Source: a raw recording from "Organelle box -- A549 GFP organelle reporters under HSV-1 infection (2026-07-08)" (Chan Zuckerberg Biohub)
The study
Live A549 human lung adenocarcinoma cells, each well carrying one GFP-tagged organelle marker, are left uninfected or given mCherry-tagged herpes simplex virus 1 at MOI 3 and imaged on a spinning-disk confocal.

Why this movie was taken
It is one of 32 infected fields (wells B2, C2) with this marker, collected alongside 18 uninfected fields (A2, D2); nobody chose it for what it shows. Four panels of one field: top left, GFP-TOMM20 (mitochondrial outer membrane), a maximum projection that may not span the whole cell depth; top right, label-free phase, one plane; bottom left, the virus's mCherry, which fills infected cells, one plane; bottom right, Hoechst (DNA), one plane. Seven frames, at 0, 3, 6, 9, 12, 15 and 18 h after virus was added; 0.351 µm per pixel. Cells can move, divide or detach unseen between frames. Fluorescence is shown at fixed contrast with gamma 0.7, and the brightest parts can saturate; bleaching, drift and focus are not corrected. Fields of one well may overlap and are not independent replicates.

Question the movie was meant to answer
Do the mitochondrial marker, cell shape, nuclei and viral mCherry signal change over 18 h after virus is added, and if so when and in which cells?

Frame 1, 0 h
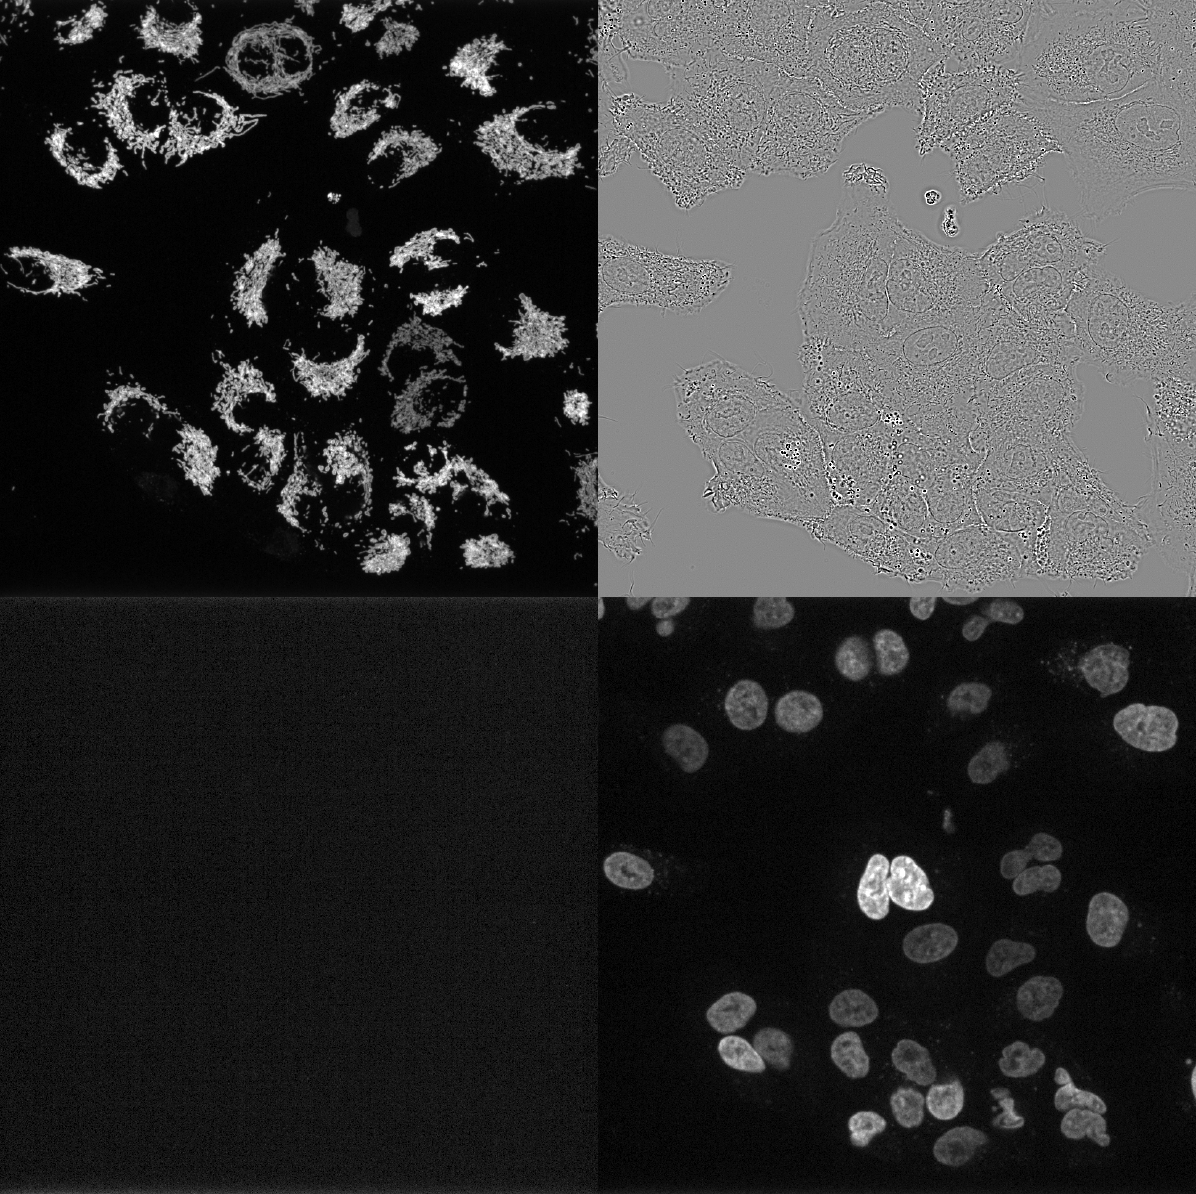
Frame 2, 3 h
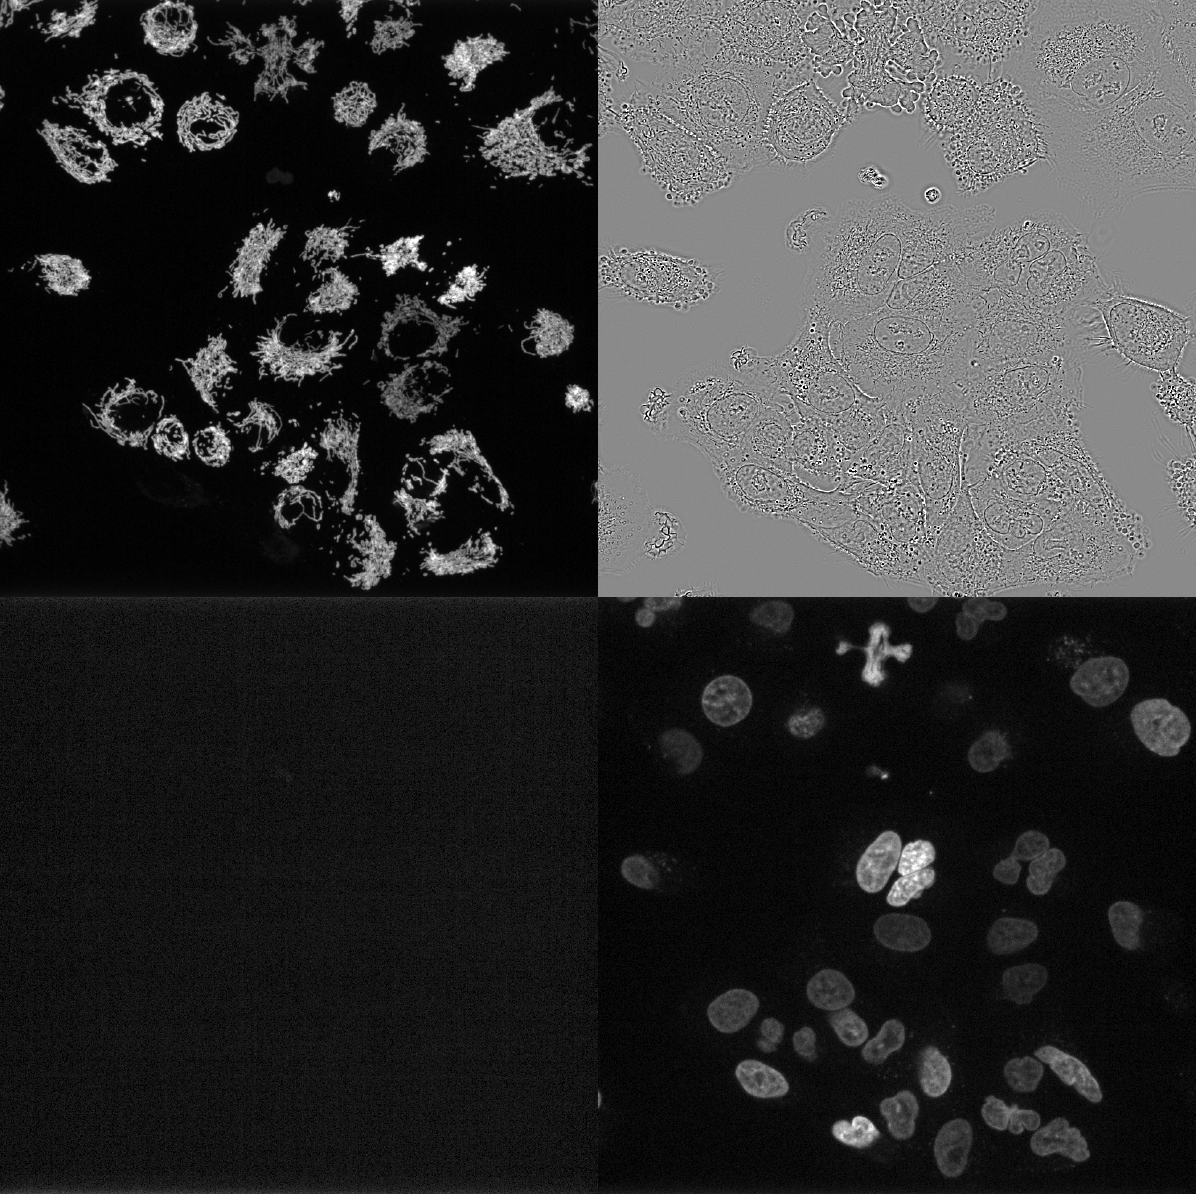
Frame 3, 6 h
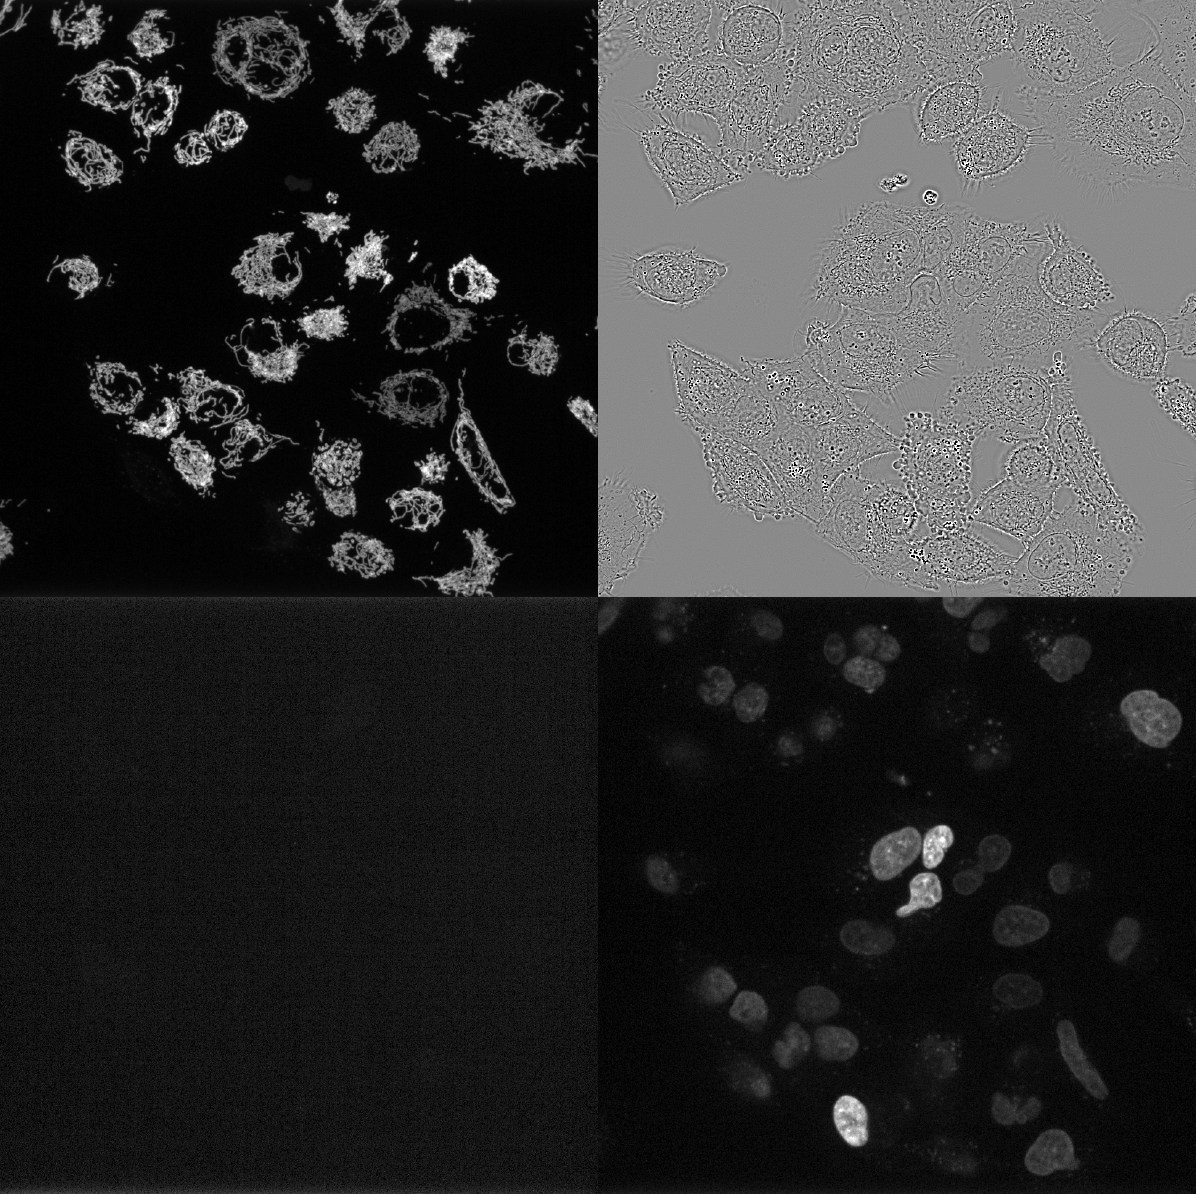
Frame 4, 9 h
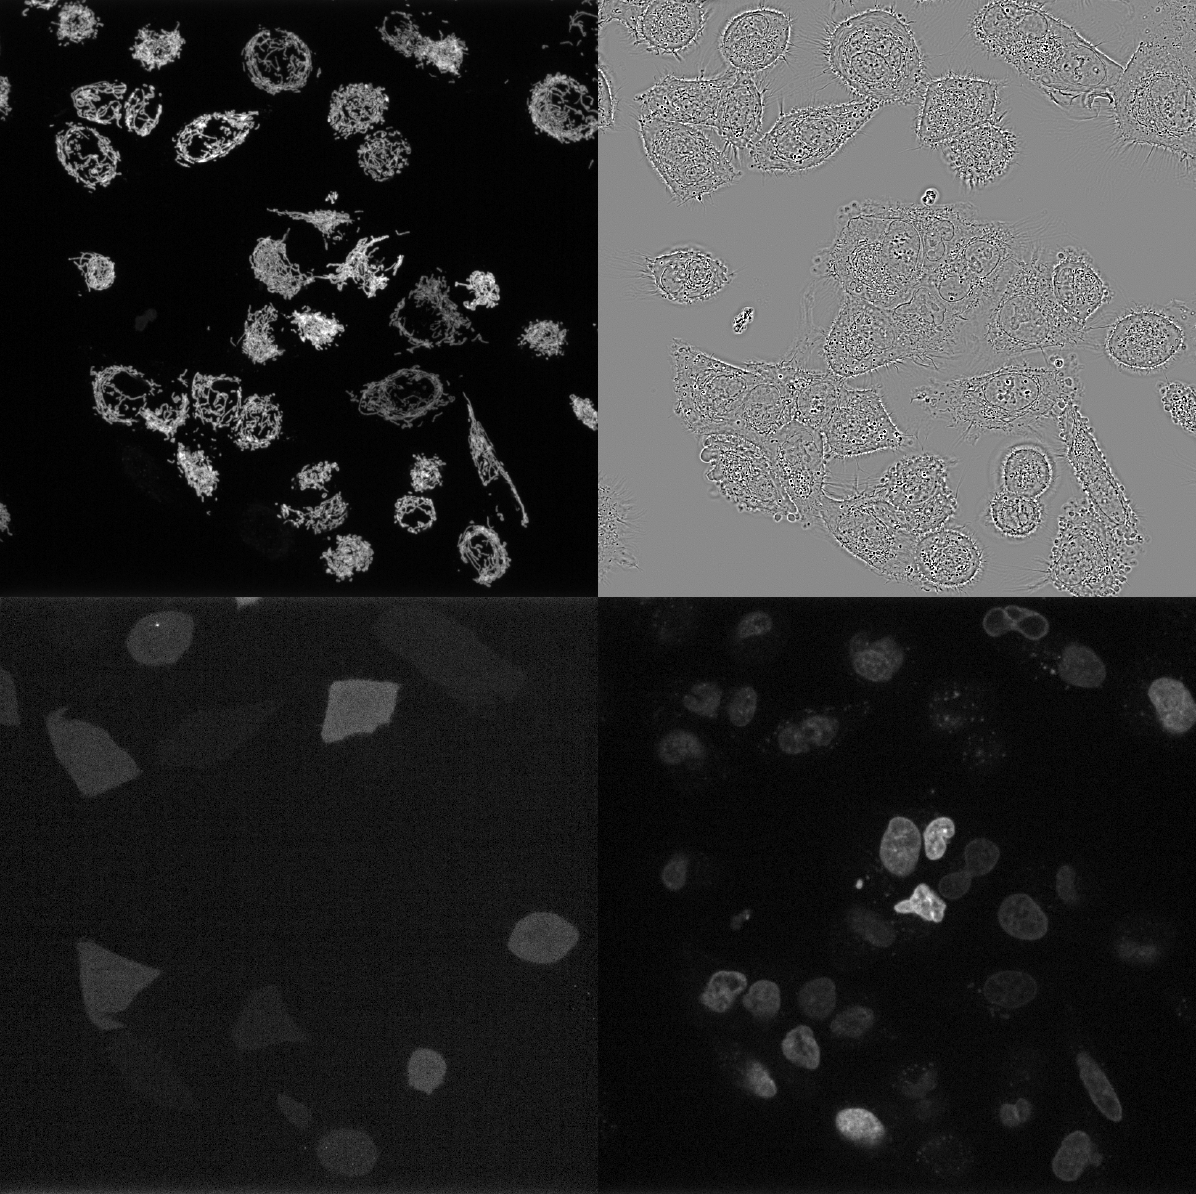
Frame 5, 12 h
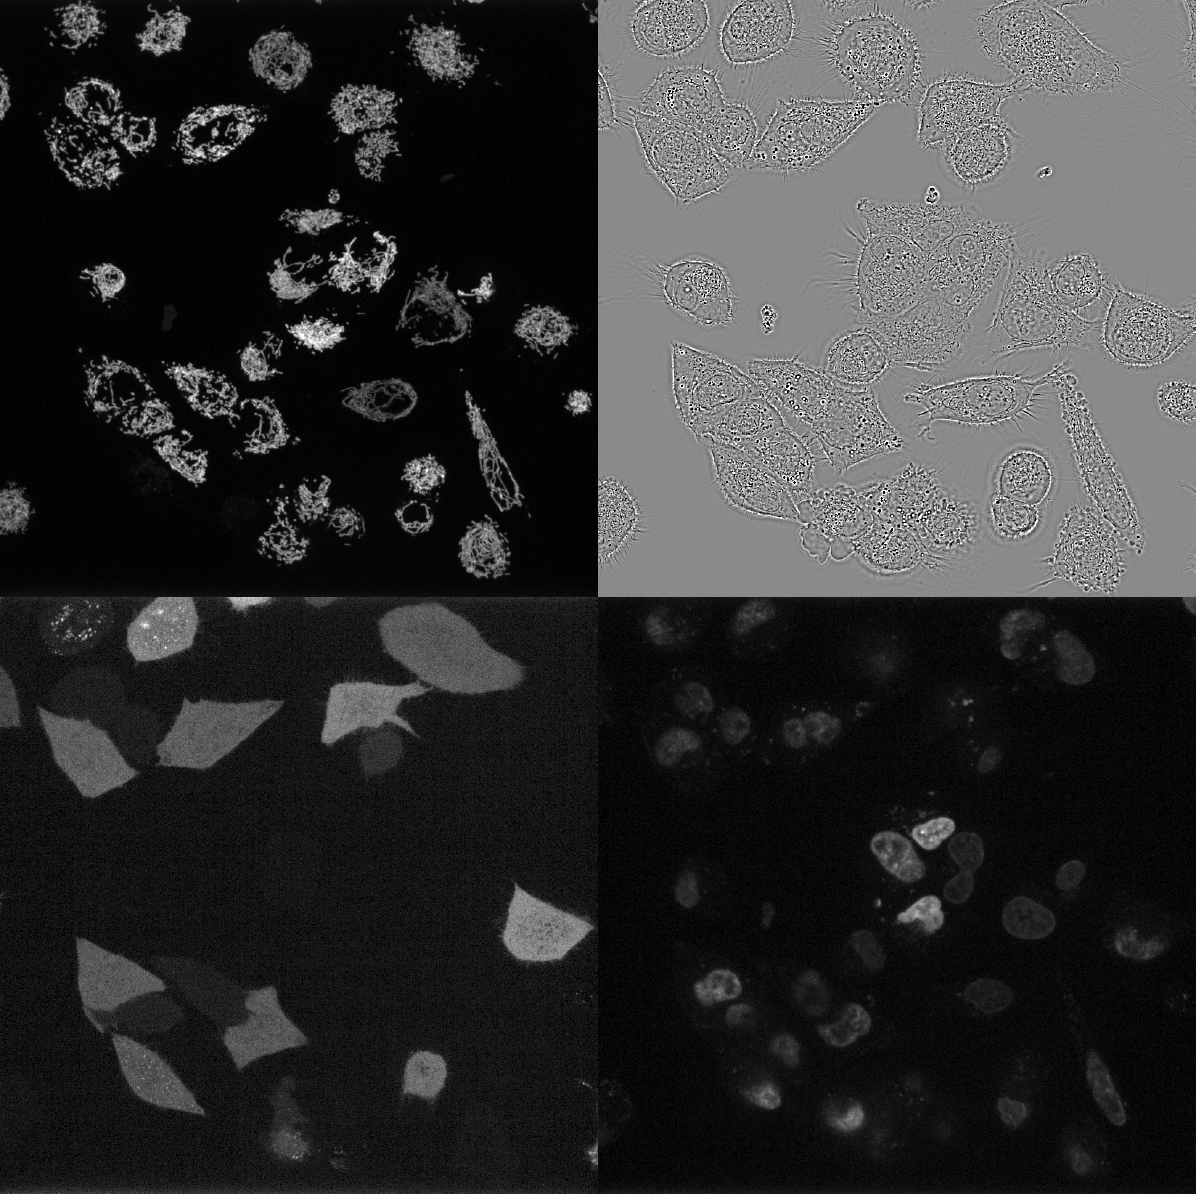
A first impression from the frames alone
Mitochondria respond in two phases: lengthening into perinuclear loops by 3-6 h, then fragmentation from 12 h. The frames show short rods at 0 h, long looping tubules at 3-6 h while most cells are mCherry-dark, and short pieces in many expressing cells from 12 h. Earlier measurements found the lengthening in all three infected fields measured and in none of the uninfected ones. Published HSV-1 reports of elongation and of fragmentation could therefore describe successive phases. Inference: an early fusion or stress response to entry or inoculum is followed by fission as viral expression advances. The link is imperfect, because some unlit cells hold short mitochondria and some expressers keep tubules.

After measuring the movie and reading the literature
Mitochondria lengthen, then shorten again, during herpes infection
In three of three infected fields of human lung cells, mitochondria became longer within 3-6 hours of adding herpes simplex virus 1, before the virus's red marker was visible, and were back to ordinary length by 15-18 hours, while none of three uninfected fields did this.

The limits come first. No mock-inoculum or inactivated-virus arm exists here, so the cause of the early change cannot be tested. Cells linked between frames do not shorten more when they light up (14 of 27) than when they stay dark (41 of 75). Late mitochondria are no shorter than in uninfected cells (p = 0.53 and 0.95 at 15 and 18 h).

What is seen is a rise and a return. At 0 h most cells hold clumps of short rods. By 3-6 h many hold long tubules, often curving around the nucleus; later many hold separate short pieces. Branch length in the main field goes from 2.31 to 2.77 um at 6 h and back to 2.32 at 18 h. Both other infected fields follow (3 of 3, two wells); none of three uninfected fields does. At 6 h, 38 of 95 infected cell regions exceed the control 90th percentile, against 6 of 92 uninfected; at 18 h, 6 of 89 against 9 of 121. So the lengthening affects a large minority clearly, not every cell. Among linked regions, 23 of 33 lengthened from 0 to 3 h in infected fields and 13 of 29 in uninfected ones.

Could the imaging make this? Controls share the projection, contrast and timing and stay flat. Density and brightness matching keep the rise, and simulated dimming, noise and blur do not create it. The fall is less safe: infected images sharpen late, and sharpening shortens the measured branches. The projection may miss part of the cell depth, and rounding cells could change what it captures; the raw stacks were not available.

The viral reporter is invisible through 6 h, so lengthening precedes it. At 12-15 h, still-dark cell regions are 0.50 um longer than lit ones (p = 0.0004), unchanged by adjusting for density, brightness and area. Without field B2_10 the gap is 0.38 um (p = 0.04); main and B2_5 are not significant alone. This links short mitochondria with expression, but does not show each cell switching. A second population, or recovery from a transient stress, remains possible.

Both states are known. PMC11045090, the nearest paper opened, measures elongation in fixed mouse cells at 8 and 12 h and cites fragmentation after 18 h. PMC9262197 sees elongation and branching, PMC7948757 puts long tubules late, PMC8609356 finds fragmentation at 18 h, and a preprint finds smaller networks at 16 h with OPA1 conversion from 6 h (PMC13585023). What is left as new is the early onset and the return within one live series. 'Fusion then fission' is inference.

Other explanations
1. Inoculum or medium change lengthens mitochondria without virus: not excluded, about 30% as sole cause of the early phase; the record does not mention mock inoculum for controls.
2. Recovery with time rather than viral breakdown: the late fall could be a transient stress response ending. About 35%. For: late lengths match uninfected cells and linked cells do not shorten when they light. Against: same-age dark cells in the same fields stay long.
3. Two populations: cells that never elongated light up first, and elongated ones light later or detach. About 30%. For: the failed linkage test. Against: 38/95 long at 6 h falls to 6/89 at 18 h, when almost all cells are lit.
4. Cell rounding or decrowding eases tracing: about 10%; density and grey matching keep the rise and tubules are visible by eye.
5. Projection, focus, bleaching: about 5% for the rise; up to 15% that it exaggerates the fall, since sharpness rises late.
6. General toxicity causes the late pieces: about 25%, viability not measured.

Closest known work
Nearest: PMC11045090 (opened, passages): HSV-1 in MEF and Vero, MOI 5, fixed or snapshot. Perinuclear elongated mitochondria; 2.0 um uninfected, 2.8 at 8 h, 2.9 at 12 h; elongation seen from 4 h; its Discussion, citing earlier work, says mitochondria are fragmented after 18 h. SAME: elongation first, shorter later. DIFFERS: other cells, elongation persists at 12 h, no reversal followed in one live series; its tomography counts suggest early fragmentation then fusion. Its text suggests Fig 2 and S3 show the elongation.
PMC9262197 (opened, passages): cryo soft X-ray, U2OS and HFF; elongated, branched mitochondria as infection progresses; no shortening phase.
PMC7948757 (opened, passages): stage-reporter HSV-1 in HFF, MOI 3; long tubules and networks at late stage 4, so elongation is late.
PMC8609356 (opened, passages): THP-1 at 18 h, fragmented, more spherical mitochondria vs heat-inactivated virus; discusses the conflict with mouse-cell hyperfusion.
PMC13585023 (opened, passages): preprint, human fibroblasts; shorter networks at 16 h, OPA1 conversion from 6 h, not with UV virus.
PMC9366835 (opened, passages): mainly HCMV.
LEFT AS NEW: lengthening already at 3 h and its return by 15 h in one live A549 series, with reporter-dark cells staying long.

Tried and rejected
Thresholded-mask skeletons merged clumps. Two non-maximum-suppression tracers missed obvious tubules; the first still gave the same rise and fall. The curvature-mask tracer was kept after overlay inspection. Isolated-object median length was too noisy. Added on review: leave-one-field-out and covariate-adjusted dark/lit tests (held, weaker without B2_10) and frame-to-frame linking (did not support shortening at lighting; links at 3 h spacing may be wrong, and single-region length is noisy, although the same links do recover the early lengthening). Perinuclear loops were seen by eye but not scored. The remaining fields were not measured.

